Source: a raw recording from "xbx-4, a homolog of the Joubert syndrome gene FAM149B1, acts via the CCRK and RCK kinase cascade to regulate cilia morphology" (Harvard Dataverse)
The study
The authors film GFP-tagged XBX-4, the worm homolog of the Joubert syndrome protein FAM149B1, in sensory cilia of live worms, wild type or mutant for dyf-18 (DYF-18 is the worm CCRK kinase). The collection was made to produce kymographs and measure particle velocities in amphid, phasmid and AWA cilia. All recordings were deposited, including those filed as not moving or discarded, so movement should not be assumed.

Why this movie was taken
It is one of several dyf-18 mutant recordings of the phasmid cilia, in the tail. Grey is XBX-4::GFP (488 nm), expressed from the xbx-4 promoter (promoter and tag order inferred from the file name); dendrites and tissue autofluorescence may also appear. Single plane, full field, 512 x 512 px at 0.133 µm per pixel (about 68 µm across); 290 frames, 0.301 s apart, 0 to 86.9 s. No stimulus is recorded; age, immobilisation and body orientation are unknown. Lightly smoothed, fixed contrast with gamma 0.57, brightest spots may clip, no bleach correction. The stack was probably motion-aligned by the authors, so shifting black edges and whole-image jumps or rotations can be artefacts.

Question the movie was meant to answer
Where is XBX-4::GFP in phasmid cilia of a dyf-18 mutant, and does any of it move along them, and if so how fast and in which direction?

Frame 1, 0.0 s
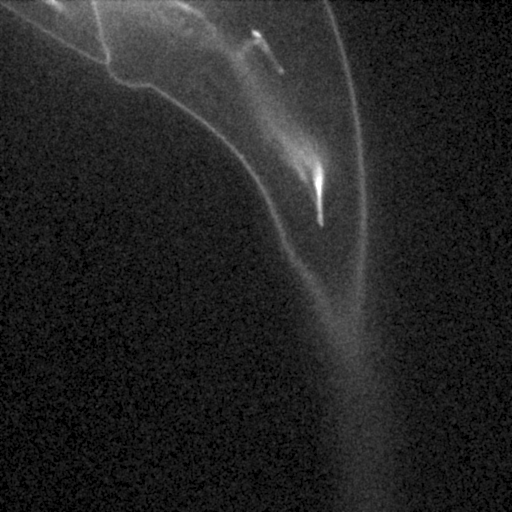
In the worm's tail, the phasmid neurons PHA and PHB, one of each per side, send dendrites backward from near the anus. Each ends in a cilium, about 8 µm long beyond a roughly 1 µm periciliary compartment (PMC11043347), reaching toward a lateral opening in the cuticle. In wild-type phasmid cilia, kinesin-2 motors carry intraflagellar transport (IFT) trains from base to tip at roughly 0.5 to 1.3 µm/s, and dynein returns them. In other work, loss of DYF-18/CCRK, which activates the MAK-family kinase DYF-5, elongates cilia (PMC9391949). This recording asks where XBX-4 sits without DYF-18, and whether it rides such trains.

XBX-4::GFP is already inside a ciliary structure, concentrated in its broad proximal part and continuing, weaker, along a thin shaft to a distal end. At about 9 µm, it is plausible for a phasmid cilium plus its swollen base. So loss of DYF-18 does not exclude XBX-4 from it. A second, fainter dendrite ends in a small swelling beside the base, and a thin line runs on from it to meet the shaft beyond the bright part; this is probably the partner phasmid neuron and its cilium. Nearer the level of the anus, another process with a bright spot at its anterior end is linked by a curved strand to the dendrite bundle. PQR, whose ciliated dendrite belongs to the left phasmid organ (PMC3176756), would fit, but this is a guess. The haze leading to the bright structure is probably out-of-focus dendrite and tissue, and the body outline probably cuticle autofluorescence.

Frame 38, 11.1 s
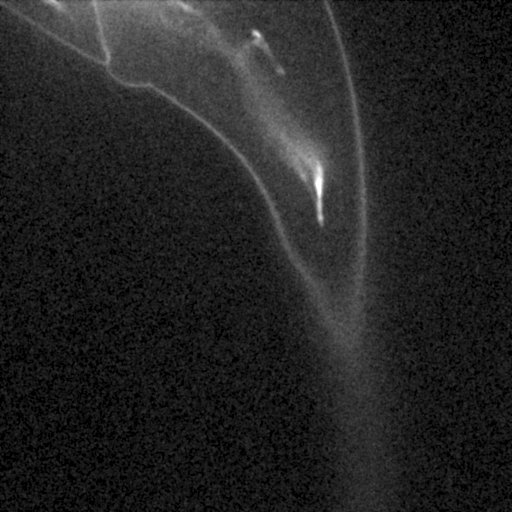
XBX-4 keeps the same overall distribution in the cilium for these 11 s: a concentrated proximal pool, a weaker shaft and a distal end with no sustained advance or retraction. Loss of DYF-18 therefore leaves a maintained pool, with no net filling or emptying visible on this timescale. That could be protein held in place, or a steady state in which entry and exit balance.

Only the most proximal part clearly changes, dimming by about 8%. The pool's peak, the shaft and the dendritic haze stay within a few per cent, so neither the shaft nor the distal end gains or loses a convincing amount of XBX-4. A loss confined to the base is more than the surrounding tissue shows. A small focus change at the swollen base could explain it, and so could some XBX-4 leaving there; the brightest pixels in the pool are clipped, which hides small losses at the peak.

No discrete particle can be followed from base to tip or back at the full 0.3 s frame rate. A train at wild-type speed would take roughly 3 to 8 s to cross the shaft, slow enough to see at this rate if it carried much of the signal. Weak trains could still be hidden by the bright pool.

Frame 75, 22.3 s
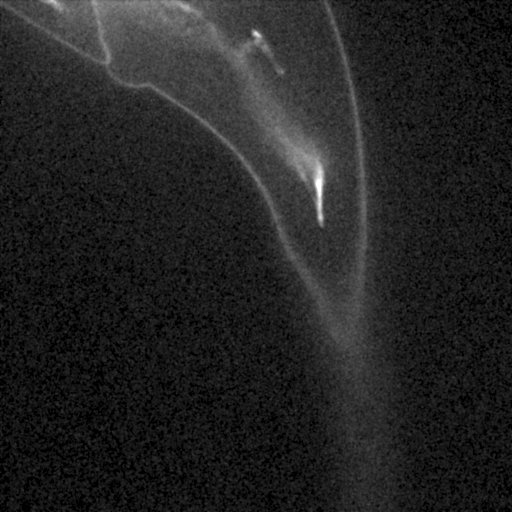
XBX-4 still occupies the whole cilium with nearly the same profile. The middle of the shaft keeps about 56% of the pool's brightness, as at the start, and the narrowing between pool and shaft stays in place, so XBX-4 has not spread evenly along the axis. The most proximal part of the pool has weakened further, to about 87% of its starting level. The tip stays where it was, and the cilium has not measurably lengthened or shortened.

The shaft and distal end hold their brightness while the base and the tissue dim slowly. Slight retention or redistribution of XBX-4 toward the shaft could do this, but so could a small change of focus that favours the shaft, and the difference is only a few per cent. A brief brightening of the shaft near 14 s, under 10%, faded within a few seconds and could not be followed to the tip.

No compact particle can be traced moving in either direction, although the full frame rate would follow one at wild-type speed. XBX-4 in the dyf-18 mutant therefore still looks like a standing distribution, with no velocity to report.

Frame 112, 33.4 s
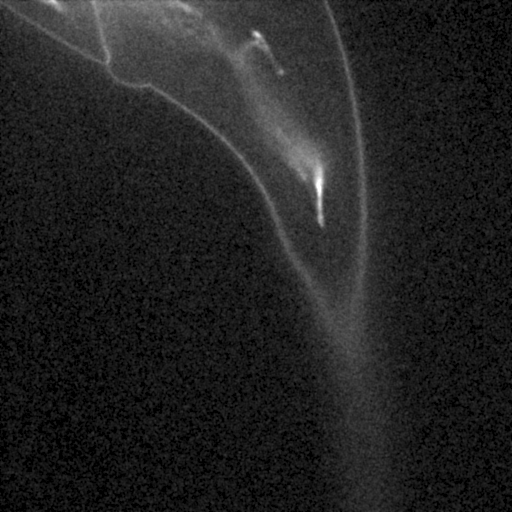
XBX-4 dims along the shaft in this interval. From about 28 to 33 s the middle of the shaft loses nearly a fifth of its signal and the distal part about 16%, while the pool's peak loses only about 5%. XBX-4 is therefore more strongly weighted toward the proximal cilium than before, although the distal end still holds signal and has not moved.

Bleaching alone would not pick out the shaft, because the haze and tissue fade slowly and smoothly over the same seconds. A slight tilt or focus change that takes the thin shaft partly out of the plane is the simplest reading. A real loss of shaft XBX-4 through transport or diffusion would look similar, but the dimming comes on over most of the shaft together and no packet is seen leaving it for the tip or the base.

No particle can be followed leaving the pool or reaching the tip. Over 33 s, the dyf-18 mutant cilium keeps its length and its base-weighted XBX-4 pool, as expected if most of the protein is retained or in balanced exchange.

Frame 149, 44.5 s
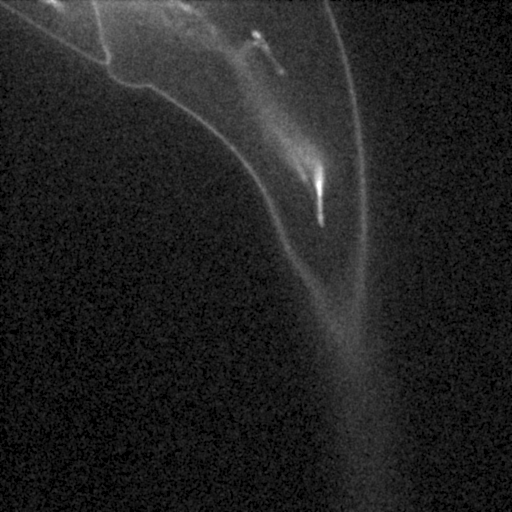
XBX-4 keeps its base-weighted distribution in the dyf-18 mutant cilium. The proximal pool stays bright, the thinner shaft carries a little under half its brightness, and the tip stays in place with a small bulge of XBX-4 just before its end. All parts fade only slightly in these 11 s. No net filling, emptying or change in length fits a steady state, whether the protein is anchored or exchanging too evenly to see.

The pool gives way to the shaft at a clear step, roughly halfway along and about 4 µm before the tip, where it has been from the start. XBX-4 may be enriched in the proximal region. Overlap of two cilia does not explain the step well: the faint process beside the base, probably the partner neuron, continues as a thin line that meets the shaft about 1 µm beyond the step, so it would add signal to the distal shaft and not to the pool.

No XBX-4 particle can be followed toward the tip or the base, and the fainter process near the anus shows no clear traffic either. Weak or rare IFT cargo remains possible, but there is no velocity to report.

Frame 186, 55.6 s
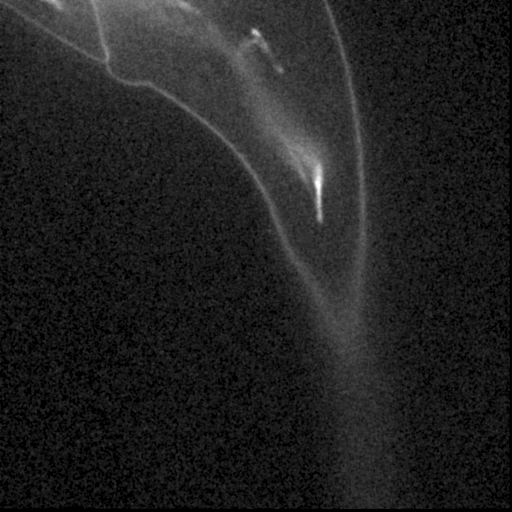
The dyf-18 mutant cilium still holds XBX-4 along its whole length, with most of it in the proximal half and a weaker distal shaft ending at the same tip. The tip lies about 0.2 µm further forward, but the anal region and the rest of the tail shift with it. This is movement of the tail or residual image alignment, and the cilium has not shortened.

The step between pool and shaft stays in the same place and just as abrupt, and the pool, shaft and distal bulge each keep nearly the brightness they had 11 s earlier. A stable border of this kind would fit a proximal domain of the cilium that holds more XBX-4, or simply a wider proximal part containing more protein; without a marker for the base or the microtubule segments the two cannot be told apart. The thin line from the faint process beside the base still meets the shaft beyond the step, so the probable partner cilium has not changed its relation to this one.

No XBX-4 particle can be followed in either direction, so directed transport has still not been seen.

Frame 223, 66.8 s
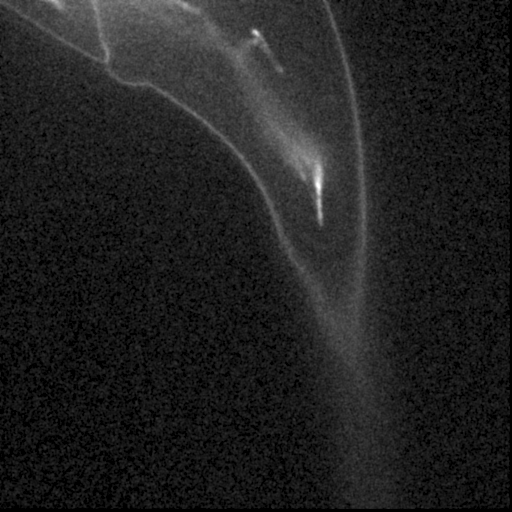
The dyf-18 mutant cilium keeps its base-weighted XBX-4 distribution: the proximal pool is bright, and a thin, weaker shaft carries signal all the way to the tip. The pool's peak drops by about a tenth over these 11 s, its largest fall so far, while the shaft holds up better.

Near the end of the interval, about 1.3 µm of shaft just beyond the step brightens by 10 to 15%, peaking near 65 s. This could be a small packet of XBX-4 entering the shaft from the pool. However, it stays in place, and nothing brightens in turn toward the tip, so a small tilt or focus change is at least as likely. It is not evidence of IFT.

The tip shows no lasting displacement along the axis, and its distance from the step is unchanged, so the cilium neither grows nor shortens. The thin line joining the faint process to the shaft is still there. The process near the anus keeps its bright anterior spot while its far end dims, consistent with defocus or bleaching.

No XBX-4 particle can be followed toward tip or base. A largely retained pool or balanced exchange both still fit.

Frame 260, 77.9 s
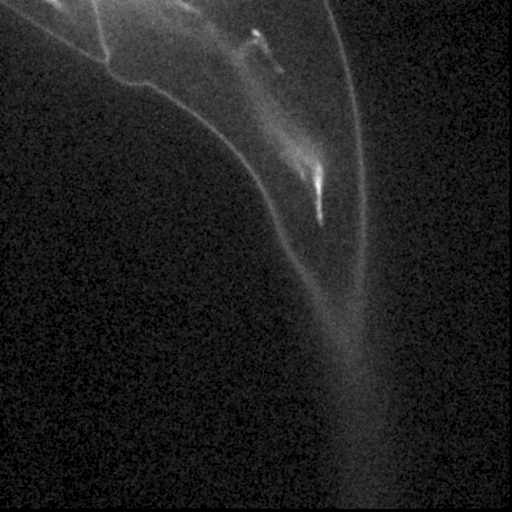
The dyf-18 mutant cilium still holds XBX-4 from base to tip, weighted toward its proximal half. The brightening of the shaft just beyond the step has faded within a few seconds, leaving the middle of the shaft at about two thirds of its starting level. The distal bulge has not dimmed with it. No wave of brightening connects the two places, so XBX-4 cannot be said to have moved from one to the other.

The pool's peak falls by only a few per cent and still ends in the same step. The tip keeps its position within the tail's jitter of one or two tenths of a micrometre, and its distance from the step is unchanged, which argues against growth or shortening. The dendritic haze and the probable partner process look the same as before, apart from slow dimming that is probably bleaching.

No XBX-4 particle can be followed in either direction. After 78 s, the stable length and base-weighted profile fit retention or balanced exchange, and there is no velocity to report.

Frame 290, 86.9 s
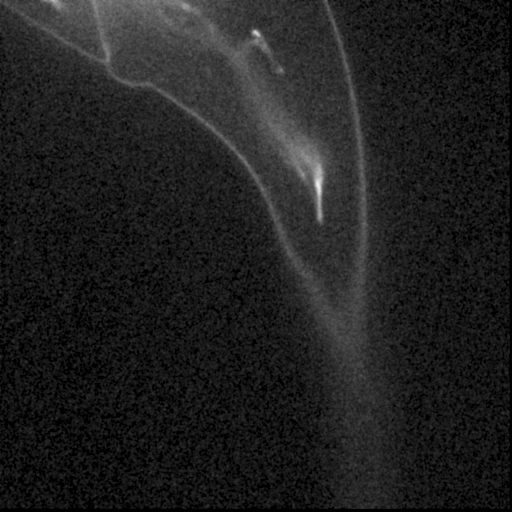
The dyf-18 mutant cilium ends the recording much as it began, with XBX-4 concentrated in the proximal half, weaker signal along the shaft, a small bulge near the end and the tip essentially in place. Little changes in these last 9 s. Compared with the start, the most proximal part has lost about 40% of its signal and the pool at least 28%, against about 20% for the haze and tissue. The peak therefore lies about 0.4 µm further along, because its proximal side has dimmed most, and this is not XBX-4 moving toward the tip. Bleaching probably explains much of the loss; a focus change or some exit of XBX-4 could explain the rest.

The faint process beside the base still continues as a thin line to the shaft, as it has throughout, which supports the guess that it is the partner phasmid neuron. It meets the shaft almost 3 µm beyond the pool's peak, so overlap does not account for the bright pool.

No XBX-4 particle can be followed either way over the 87 s at full frame rate. Repeated trains at 0.3 to 1 µm/s, each carrying about a tenth of the local signal, would have stood out in the shaft and pool. Retention and balanced exchange remain indistinguishable, and rarer or weaker IFT cargo is not excluded.

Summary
The phasmid neurons extend dendrites backward into the tail, each ending in a sensory cilium. In wild-type cilia, kinesin-2 carries IFT trains toward the tip and dynein returns them. In other work, loss of DYF-18/CCRK elongates cilia, in part through DYF-5 (PMC9391949).

Without DYF-18, XBX-4::GFP still occupies a ciliary structure about 9 µm long, probably one cilium with its swollen base. A fainter process beside it, probably the partner phasmid neuron, sends a thin line to the distal shaft. Throughout, most XBX-4 lies in the proximal half, a step leads to a weaker shaft, and a small bulge precedes the tip. These landmarks stay in place. The shaft lost nearly a fifth of its signal from about 28 to 33 s, and a short part of it brightened near 65 s without travelling; small tilt or focus changes are the likeliest cause of both. The tip stayed within about half a micrometre, with no growth or shortening. By the end the base had dimmed about 40% and the pool at least 28%, against about 20% for the haze and tissue, probably largely through bleaching. The pattern fits either retained protein or balanced exchange.

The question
Location is answered: in this dyf-18 mutant recording, XBX-4 extends through the cilium to the end of the visible shaft and is strongest proximally at all times. DYF-18 is therefore not essential for XBX-4 to enter the cilium or reach its distal shaft. The exact base is uncertain without a marker. Two wild-type recordings of the same reporter also show a bright proximal part, a step and a weaker shaft, so this pattern is not peculiar to the mutant, although amounts and lengths cannot be compared.

No directed movement was detected, so there is no speed or direction to report. Along the cilium, at all 290 frames, no track runs toward the tip or the base. Simulated trains added to the recording at 0.3 to 1 µm/s, one about every 2 s and each 10% of the local signal, were readily detected, and at 0.5 to 1 µm/s so were 5% trains. Weaker or very rare cargo could still be missed. The wild-type recordings and a second dyf-18 recording gave no clear directed movement either, so its absence here cannot be blamed on loss of DYF-18.

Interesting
1. The proximal pool narrows into the shaft at a fixed step about 4 µm before the tip. XBX-4 could favour the doublet-microtubule middle segment, or the proximal part could simply be wider or include the periciliary swelling. Confidence in the step is high, in its cause low. Overlap with the partner cilium is unlikely, because that process meets the shaft about 1 µm beyond the step. Transition-zone and axoneme markers would separate the rest.

2. XBX-4 forms a small bulge about 1 µm before the tip throughout the recording. This could be cargo held before dynein-driven return, a bend, or the ending of the partner cilium, which joins just before it. Confidence in the bulge is high, in its cause low. Single-neuron labelling, plus photobleaching the tip, would test for overlap and turnover.

3. The process near the anus, about 6 µm long, keeps a bright spot at its anterior end and a weaker one at its far end, and a curved strand links it to the dendrite bundle. That link makes PQR, whose dendrite belongs to the left phasmid organ (PMC3176756), likelier than the other side's phasmid. Confidence in its identity is low. A PQR-specific marker would help to identify it.

